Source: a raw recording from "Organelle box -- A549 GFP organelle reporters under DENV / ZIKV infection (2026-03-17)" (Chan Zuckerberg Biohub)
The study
Live A549 human lung adenocarcinoma cells, each well carrying one GFP-tagged organelle marker, were imaged in 3D on a spinning-disk confocal with dengue virus, with Zika virus or uninfected.

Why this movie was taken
It is one field of many in a systematic collection and was not chosen for what it shows. This field is from dengue well C2; companion movies with the same marker show other fields of that well, Zika well D2 and uninfected well A2. Left panel: GFP-tagged H2BC21, a chromatin marker, as a maximum projection that may not span the full cell depth (gamma 0.7, fixed contrast; the brightest parts can saturate). Right panel: label-free phase of the same field, one plane, reconstructed from brightfield. Scale 0.353 µm per pixel. Five frames, at 0, 6, 12, 18 and 24 h after the first frame; filming began a few hours after virus was added, exact delay and dose not given. No channel reports which cells are infected. Cells can move, divide or detach unseen between frames. Bleaching, drift and focus are uncorrected. Fields of one well may overlap and are not independent replicates.

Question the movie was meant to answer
Do the nuclei, cell shape or cell number change over 24 h in a dengue-exposed well, and if so how?

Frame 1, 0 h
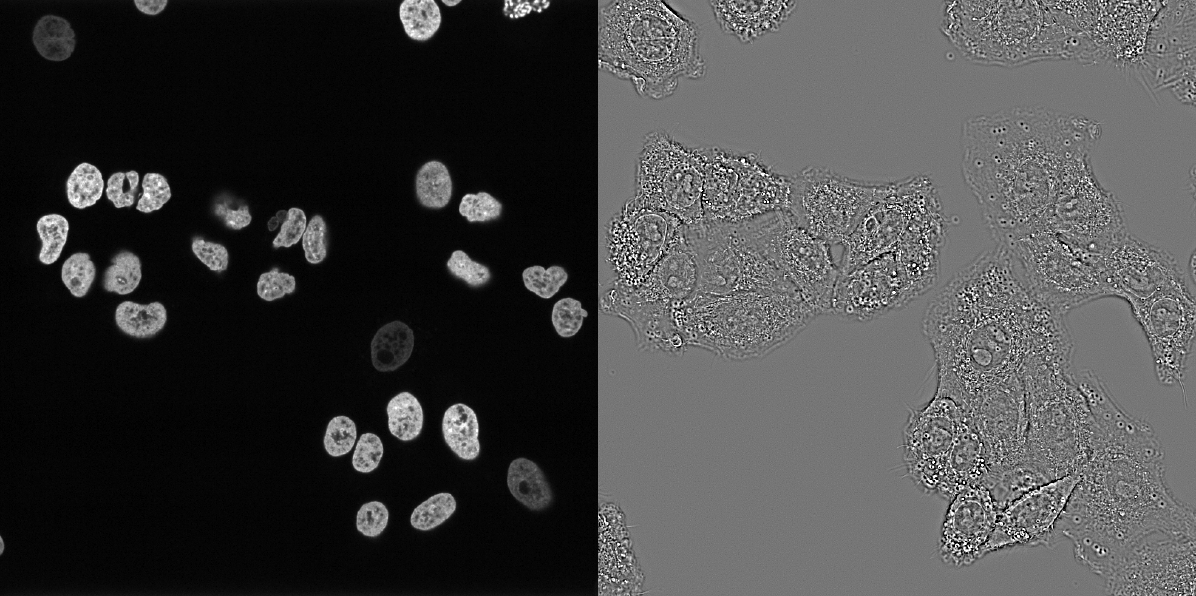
These are A549 lung epithelial cells, which normally spread on the substrate, adhere to neighbours in islands, migrate and divide about once a day. H2BC21 is a histone H2B that is built into nucleosomes, so its GFP tag reports where chromatin lies and how compact it is. Dengue virus copies its RNA on remodelled ER membranes in the cytoplasm, so nuclear change could come indirectly, through stress, cell-cycle disturbance or death. It could also be more direct: in infected liver cells some viral capsid protein enters the nucleus and binds core histones, H2B included (PMC3164731). The series asks whether nuclei, cell shape and cell number shift over a day of exposure.

At this point the population looks largely intact. About 30 nuclei, some cut by the edge, are nearly all in interphase: chromatin is finely textured and excluded from dark holes that are probably nucleoli. Phase shows flat, granular cells in islands with thin spread margins and open substrate to grow into. A few large nuclei carry much less H2B-GFP, most likely from uneven expression. Several nuclei are lobed or notched, and one has small faint bodies beside it resembling micronuclei; aneuploid A549 cells often show this without virus. One nucleus at the top edge holds bright chromatin clumps, either early mitotic condensation or dying. Nothing here identifies infected cells.

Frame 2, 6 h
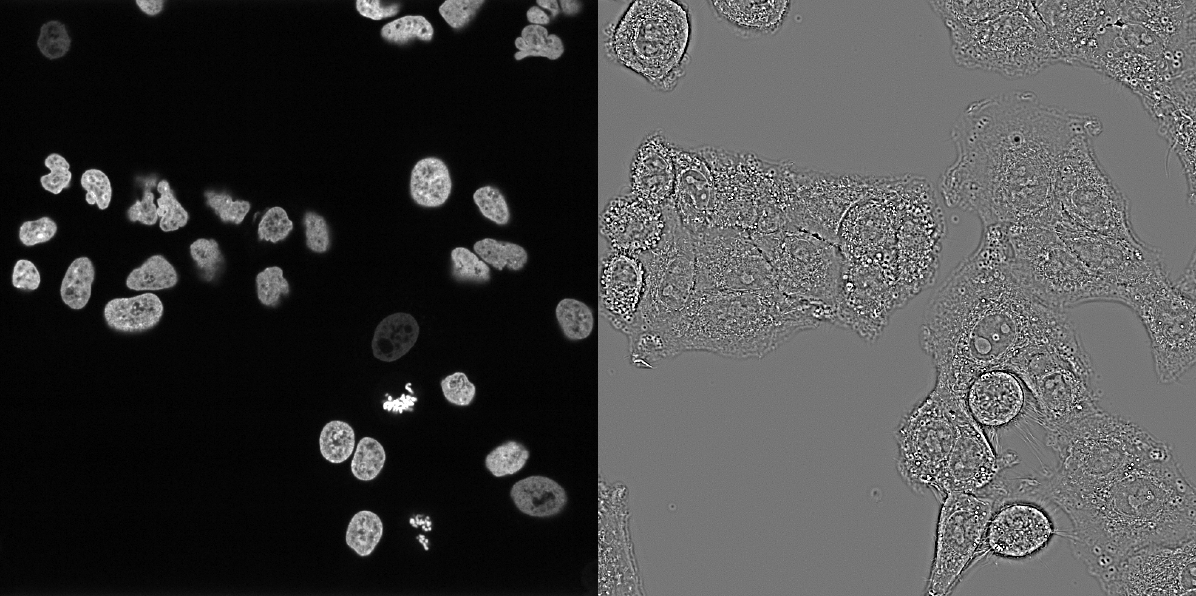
Some cells are entering mitosis, so at least part of this dengue-exposed population is still cycling. In the lower island, two cells have rounded up, leaving thin retraction fibres on the substrate, and their H2B-GFP is packed into intensely bright clumps. One holds a rough plate with a chromosome-like piece off to the side, fitting prometaphase with incomplete alignment. The other has two ragged clusters, either a disordered prometaphase or an abnormal separation; early death is less likely while the cell body stays smooth and unblebbed.

The left island has gained about two nuclei, and small compact ones now sit in thicker cells at its edge, probably daughters of unseen divisions, although migration could contribute. The clumped nucleus at the top edge is gone, with lobed interphase nuclei nearby, which favours mitosis over death if they are its descendants. The faint large nucleus in the lower island remains faint, supporting uneven expression. No clear cytopathic effect is visible, and two mitoses cannot establish a viral influence.

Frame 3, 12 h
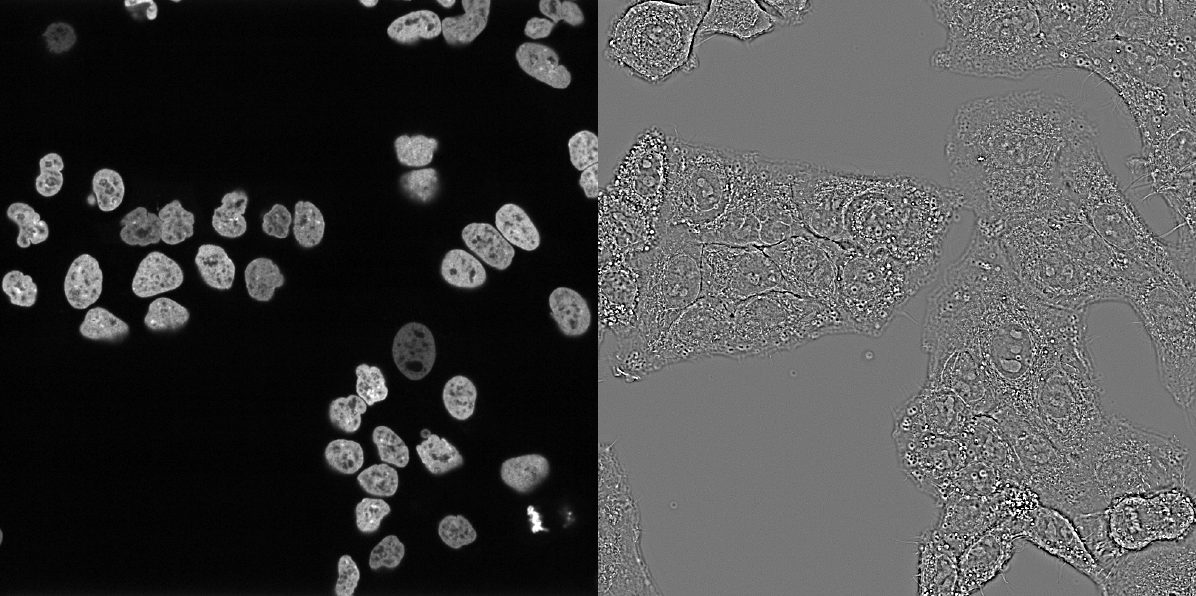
Division now dominates: the lower island has gone from about nine nuclei to about 14, and neither of its two mitotic figures from 6 h remains. Clustered small, lobed nuclei have replaced them and are probably daughters, although migration may add some. One irregular nucleus there has a small separate chromatin body beside it. A missegregated chromosome could produce that micronucleus, but its descent from the misaligned mitosis cannot be traced. Nearby, a rounded, elongated cell holds one bright chromatin mass and a fainter, blurred one about 11 µm away, probably anaphase with one set lying outside the captured depth. It sits where a large, rather dim interphase nucleus lay at 6 h, its likely parent.

Above, a large nucleus has given way to two abutting ones in a spread cell sheet. They are probably sisters, and cytokinesis may be incomplete since phase shows no clear border between them. One nucleus in the left island also seems to have become two. The faint nucleus stays intact. No cell is clearly detaching or blebbing, so dengue exposure has not halted cycling here. A dense granular patch now lies between lower-island cells with almost no H2B-GFP; it may be crowded vesicles or debris from a death between frames.

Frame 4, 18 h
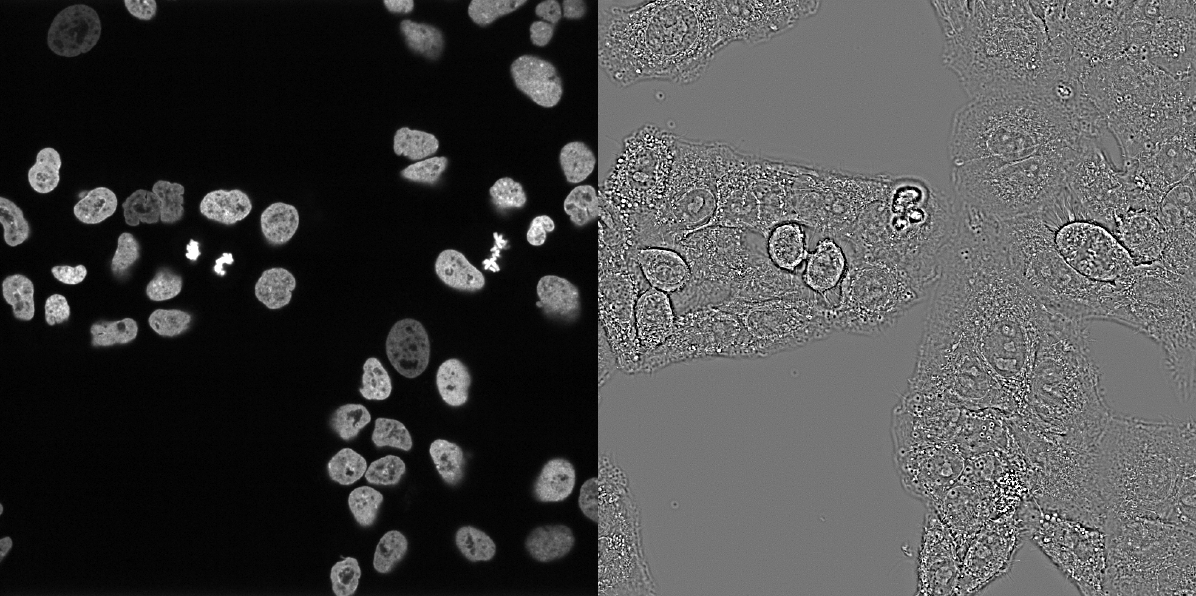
Cycling continues, but one cell has probably died. In the left island, two dense chromatin sets lie in two abutting rounded cells, fitting late anaphase or telophase with cytokinesis under way. Nearby, two small, bright nuclei in still-rounded neighbours are probably daughters just entering G1. Across the gap, a rounded cell with retraction fibres holds a ragged chromosome plate, late prometaphase or metaphase. The left island goes from about 15 nuclei to 17 chromatin bodies.

At that island's tip, one of two adjacent nuclei is gone and phase shows a cluster of refractile, bleb-like bodies holding only a trace of H2B-GFP. This suggests apoptosis, with chromatin lost or outside the captured depth, though settled debris is possible. A single death cannot be attributed to dengue.

In the lower island, the mitotic cell has flattened and lobed nuclei have become smoother, as expected when daughters decondense and spread in G1. The nucleus that carried a micronucleus still has a faint, blurred body beside it, so the micronucleus probably persists partly out of focus rather than having dissolved or rejoined the nucleus. In HeLa cells most micronuclei persist in this way (PMC7502055).

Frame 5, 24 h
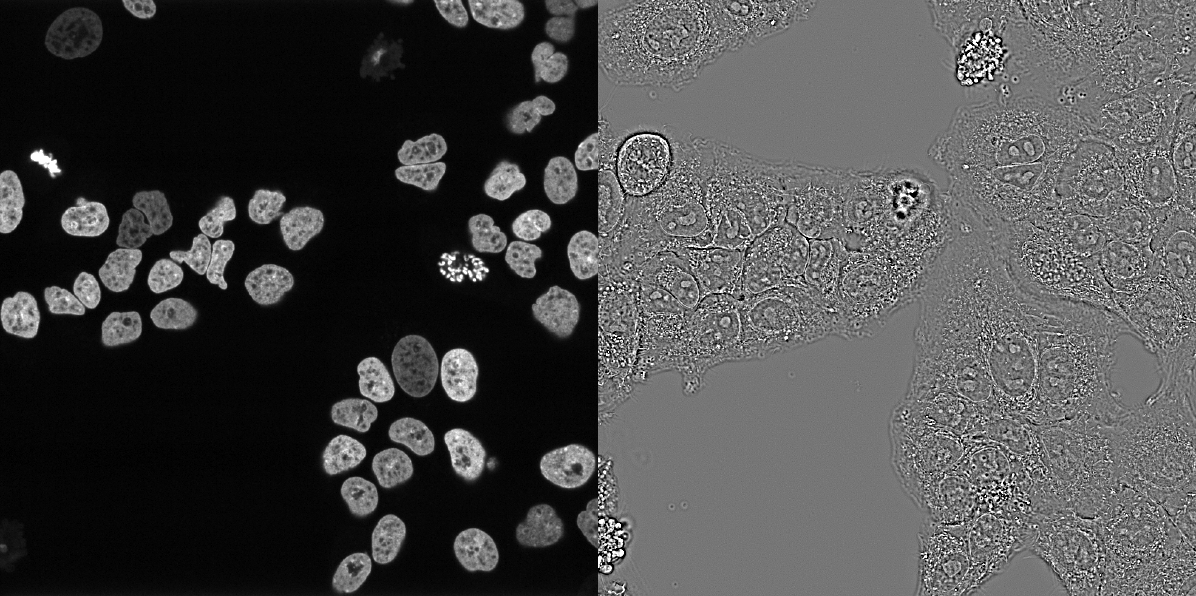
Division and death now run side by side: chromosomes are still condensing in cycling cells while probably two more cells die. In the left island, a rounded cell holds a compact metaphase plate. Across the gap, the interphase nucleus beside the 18 h mitosis has resolved into discrete chromosomes in a still-flat cell, fitting late prophase or early prometaphase. Its former mitotic neighbour is replaced by two lobed nuclei, probably daughters. Irregular paired nuclei likewise mark the left island's completed anaphase.

At the upper sheet's edge and in the lower-left cells, two clusters of refractile blebs have appeared. The lower-left one lies where a nucleus was at 18 h, the upper one about 15 µm from the nearest earlier nucleus. In both, faint H2B-GFP fills the scalloped blebs around a small brighter core. The sharp outlines argue against simple blur and suggest that the nucleus has broken down and histone has spread through the dying, blebbing body, by late apoptosis or lysis. The earlier bleb cluster at the left island's tip persists without clear chromatin.

Division roughly balances loss, and surviving nuclei keep normal texture. Late deaths could reflect dengue, but three in one field cannot show it. The small chromatin body beside the lower-island nucleus is distinct again, and a left-island nucleus keeps a similar satellite first seen at 12 h, so these micronucleus-like bodies last for hours.

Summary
A549 cells grow as adherent islands: a cell rounds up to divide, and its daughters flatten and rejoin their neighbours. H2B-GFP follows chromatin through this cycle. At 0 h nearly all nuclei are in interphase. By 6 h two rounded lower-island cells hold condensed chromosomes, at least one with an outlying piece. By 12 h small clustered nuclei, probably daughters, have replaced them, and the lower island has grown to about 14 nuclei. At 18 h one pair of cells is in late anaphase or telophase, while a cell across the gap carries a ragged chromosome plate. At 24 h new mitoses include a metaphase plate.

Visible nuclei rise from about 30 at 0 h to 36, 46 and then just over 50 at 18 h. They then level off, so division and loss roughly balance only in the last interval. One probable death appears at 18 h and two more at 24 h. Mitotic timing cannot be measured at 6 h spacing.

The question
Partly answered. Cell number rises by roughly two thirds, mostly by 18 h (compare 0, 12 and 18 h), with division the likely main source, although cells crossing the edges contribute. Cell shape changes mainly through mitotic rounding (6, 18 and 24 h) and respreading. The islands become more crowded and close some gaps. Most interphase nuclei keep their texture and nucleolar holes; lobing comes and goes, often after division. Clear bleb-like remains appear only at 18 and 24 h; a granular patch in the lower island from 12 h is ambiguous. No field-wide cytopathic effect is visible.

Companion fields give limited context. By one counting method nuclei rise about 1.6-fold here, 1.9-fold in two other dengue fields, 2.0-fold in a Zika field, and 1.9- and 2.4-fold in two uninfected fields. This field is the slowest, but the dengue and uninfected ranges touch and field edges and density differ, so slowed growth is not shown. Blebbed bodies with dispersed H2B-GFP also occur in dengue and Zika companions and were not noticed in the readable uninfected frames, one field having no usable chromatin image at 6 and 12 h. That fits a virus-linked death but cannot establish it with one well per condition and no infection status. Lobed nuclei and micronuclei occur in uninfected cells too.

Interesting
1. Division errors may recur: a misaligned chromosome piece (6 h), small bodies beside nuclei (0 h, and persisting beside two nuclei from 12 to 24 h), and two nuclei abutting in one spread cell from 12 to 24 h, possibly failed cytokinesis. Confidence is moderate for binucleation and low for any viral role, because A549 is aneuploid and uninfected fields show micronuclei. Film every few minutes with a membrane marker and compare wells.

2. The dim upper-left nucleus shrinks from about 16 µm to 11 µm across by 12 h while its cell is compact, then reaches about 19 µm once the cell spreads (18 and 24 h). Spreading may flatten the nucleus; growth or replacement by another cell could also explain it. Confidence is low to moderate. Measure nuclear volume in full stacks with denser tracking.

3. The dying cells at 24 h show faint H2B-GFP filling the blebs around a small brighter core, instead of the bright condensed fragments typical of apoptosis. The sharp bleb outlines make simple defocus unlikely, so histone has probably spread through the body by lysis or late secondary necrosis. Confidence is low to moderate. Test with caspase-3/7 and membrane-permeability dyes, full-depth imaging and dengue antigen staining.

4. A lobed nuclear pair in the left island loses roughly 60% of its H2B-GFP brightness between 0 and 18 h, while its neighbours hold steady, which argues against bleaching. Chromatin spreading, silencing of the tag or replacement by other cells could explain it. Confidence is low; test with frequent full-depth imaging and a DNA dye.

